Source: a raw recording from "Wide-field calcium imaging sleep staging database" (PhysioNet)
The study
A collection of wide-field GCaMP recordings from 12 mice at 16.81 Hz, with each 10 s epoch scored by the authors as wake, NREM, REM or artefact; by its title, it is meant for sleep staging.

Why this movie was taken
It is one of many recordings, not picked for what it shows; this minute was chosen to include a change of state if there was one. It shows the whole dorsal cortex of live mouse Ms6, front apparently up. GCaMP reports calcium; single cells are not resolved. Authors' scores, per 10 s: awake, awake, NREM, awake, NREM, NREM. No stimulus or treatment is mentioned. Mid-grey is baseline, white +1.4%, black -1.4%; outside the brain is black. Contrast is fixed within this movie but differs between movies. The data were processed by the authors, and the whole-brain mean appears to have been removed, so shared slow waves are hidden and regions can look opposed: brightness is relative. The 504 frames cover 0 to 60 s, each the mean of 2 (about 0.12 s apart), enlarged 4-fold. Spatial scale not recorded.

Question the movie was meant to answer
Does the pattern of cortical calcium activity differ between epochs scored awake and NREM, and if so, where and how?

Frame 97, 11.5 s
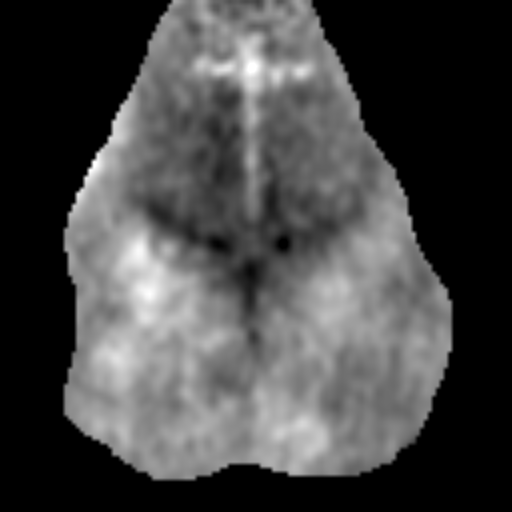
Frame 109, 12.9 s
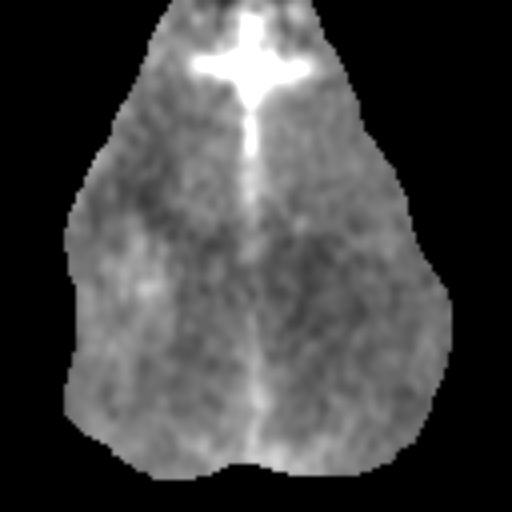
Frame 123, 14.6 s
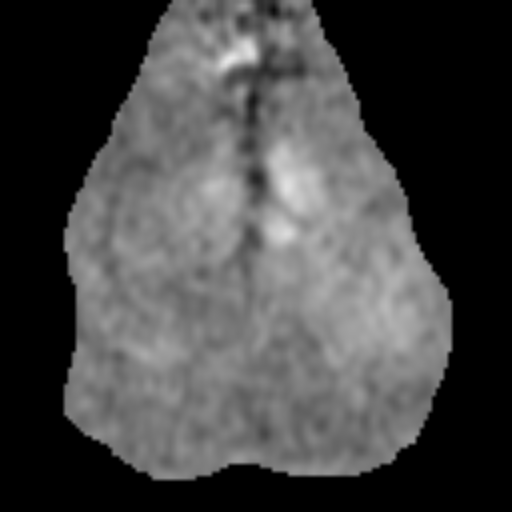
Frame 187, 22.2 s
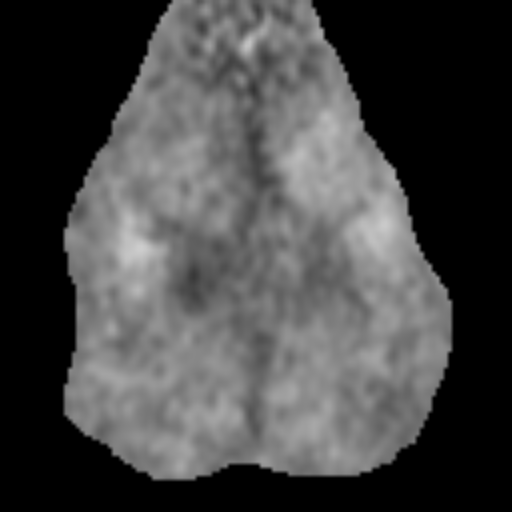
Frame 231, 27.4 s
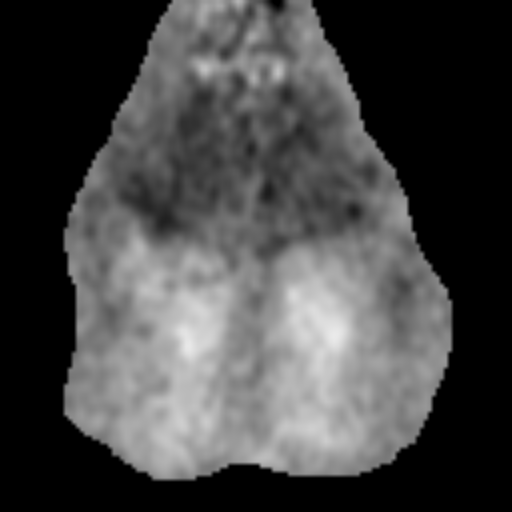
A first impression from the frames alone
One stereotyped composite event occurs under both state scores. Seen: a midline flare with a dark posterior midline comes just before a front-back split at 9.9 s (scored awake), 45.4 s (NREM) and 58.6 s (NREM). The first two continue through a frontal T flare, a flare at one lateral frontal edge and patchy recovery over about 3 s; the third is cut off by the end of the movie. Inference: a brief movement or microarousal with its vascular response could be one event type that the 10 s score ignores. Some paired parietal activity outlasts the flare and arcs, so a neuronal part is likely. These events add strongly to the split contrast and could inflate any awake/NREM difference.

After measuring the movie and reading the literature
Movement-like flash recurs under wake and sleep labels
Three times in one minute in one mouse, once in a period scored awake and twice in periods scored as sleep, a sudden flash along the brain's midline came with a front-dark, back-bright pattern; a brief body movement or mini-awakening is the likeliest cause, but this could not be tested.

The first reader saw one composite event three times: a midline flash, a front-dark, back-bright cortex, then a frontal T-shaped flare, under both state scores. No EMG, EEG, video or reflectance channel was available, so its cause is untested.

The onset is real at 3 of 3 times: 9.9 s (awake), 45.3 s and 58.4 s (NREM). The midline brightens within one or two frames as frontal cortex dims relative to a paired parietal brightening. Smoothed onset maps correlate 0.77-0.84. With a template from the other two events, no other frame in four movies of this mouse exceeds any event on midline and cortex together, although event 1 is weak on cortex alone.

Several details fail. Flash and split share a frame, and at 45 s frontal dimming starts about 0.4 s earlier. The third split is gone within half a second, so it is not just cut off. The T flare follows 2 of 2 testable events, but an equal one at 28.8 s follows a split without a midline flash. A whole-sequence template does not beat phase-randomised data. Only the onset is stereotyped.

It recurs clearly in 1 of 5 other movies, and in 1 of 3 mice. Ms6_fc8 shows the sequence at 14.8 s in NREM, and its f127 best matches all three posterior midline patterns there; its automatic joint count is not significant (p=0.21). At 42.8 s, awake, its midline turns from white to black in one frame. fc11 has partial cases by eye but no joint frame; fc4 has none; Ms9 often has the opposite parietal sign.

The best explanation, at about 65%, is a brief movement or microarousal. The fast part follows sinuses and sutures; I infer displacement or sinus pressure. The slow T is probably vascular, and the smooth parietal pair probably neuronal. Removing the brain-wide mean could have produced the frontal dimming. Event 1 matches the NREM events at the midline at only 0.36-0.40, against 0.79 between them, so two causes may share a signature.

The warning about state contrast is half right. In this minute the events hold 34% of split energy in 16% of the time, but removing them raises the NREM/awake ratio of split variability from 1.9 to 2.6: they hide it.

Nearest opened is PMC11931294: fast draining and meningeal vein changes at awake locomotion onset. Vascular changes at NREM microarousals (PMC9941497) and fidget-driven signals (PMC8802326) are also known. The record describes no such event. What is left is one mouse's similar onset in NREM-scored epochs: a new case of a known kind, useful as a quality-control warning.

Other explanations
(a) Ordinary NREM front-back slow waves meeting chance vascular flares (about 12%). For: splits as large or larger than two of the events without a midline flash at 25.5, 27.4, 41.8 and 54.7 s; at event 2 dimming precedes the flash; midline and cortex scores otherwise uncorrelated. Against: joint count exceeds shifts (p=0.009, partly circular), and event 1 occurs in an awake epoch. (b) Purely mechanical or correction artefact, no neuronal part (about 11%). For: suture-like arcs, bright-dark spots, sign flip in fc8. Against: parietal foci are smooth, off the vessels, sometimes one-sided. (c) Two kinds of event sharing one midline signature, e.g. movement awake and microarousal or twitch in sleep (about 12%). For: midline match 0.79 between the NREM events, 0.36-0.40 with event 1; longer plateau at event 1. Inseparable without EMG/EEG.

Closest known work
Nearest opened: PMC11931294 (passages read). Spontaneous locomotion in awake mice gives a fast early HbT decrease in large draining veins from the sagittal sinus and in meningeal veins, before the cortical HbT rise. Same: abrupt midline venous/dural change, later slow vascular change. Differs: locomotion measured, awake only, intrinsic imaging of a somatosensory thinned window. Left as new: only that a similar midline onset, with a front-back GCaMP split, is seen in NREM-scored as well as awake-scored epochs of one mouse. PMC9941497 (passages read): arterioles constrict at microarousals in NREM and intermediate sleep; two-photon, no dorsal cortex map. PMC8802326 (passages read): fidgets drive much spontaneous neural and haemodynamic signal; no composite described. PMC7758068 (passages read): head-fixed mice move rapidly between wake and sleep; 5 s scoring. Search abstracts only, not opened: PMC4181491 (most dural vessels constrict in locomotion); PMC8291975 (microarousals and local arousals in NREM).

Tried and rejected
Could not be run: EMG, EEG or video alignment; reflectance channel; displacement estimate (no raw anatomical image); all recordings. Came out against: whole-sequence template versus phase-randomised surrogates (a weak test since surrogates keep the dominant front-back mode, but no support for a stereotyped 3 s sequence); joint count in each of the other three Ms6 movies (fc8 p=0.21, fc11 and fc4 zero); T flare as event marker; flash leading the split; events inflating the awake/NREM split variability. Repeated or spliced frames: none. Searches on brain motion, sinus artefacts in corrected GCaMP, and movement in widefield imaging found no description of this composite; a last search was refused, quota spent.

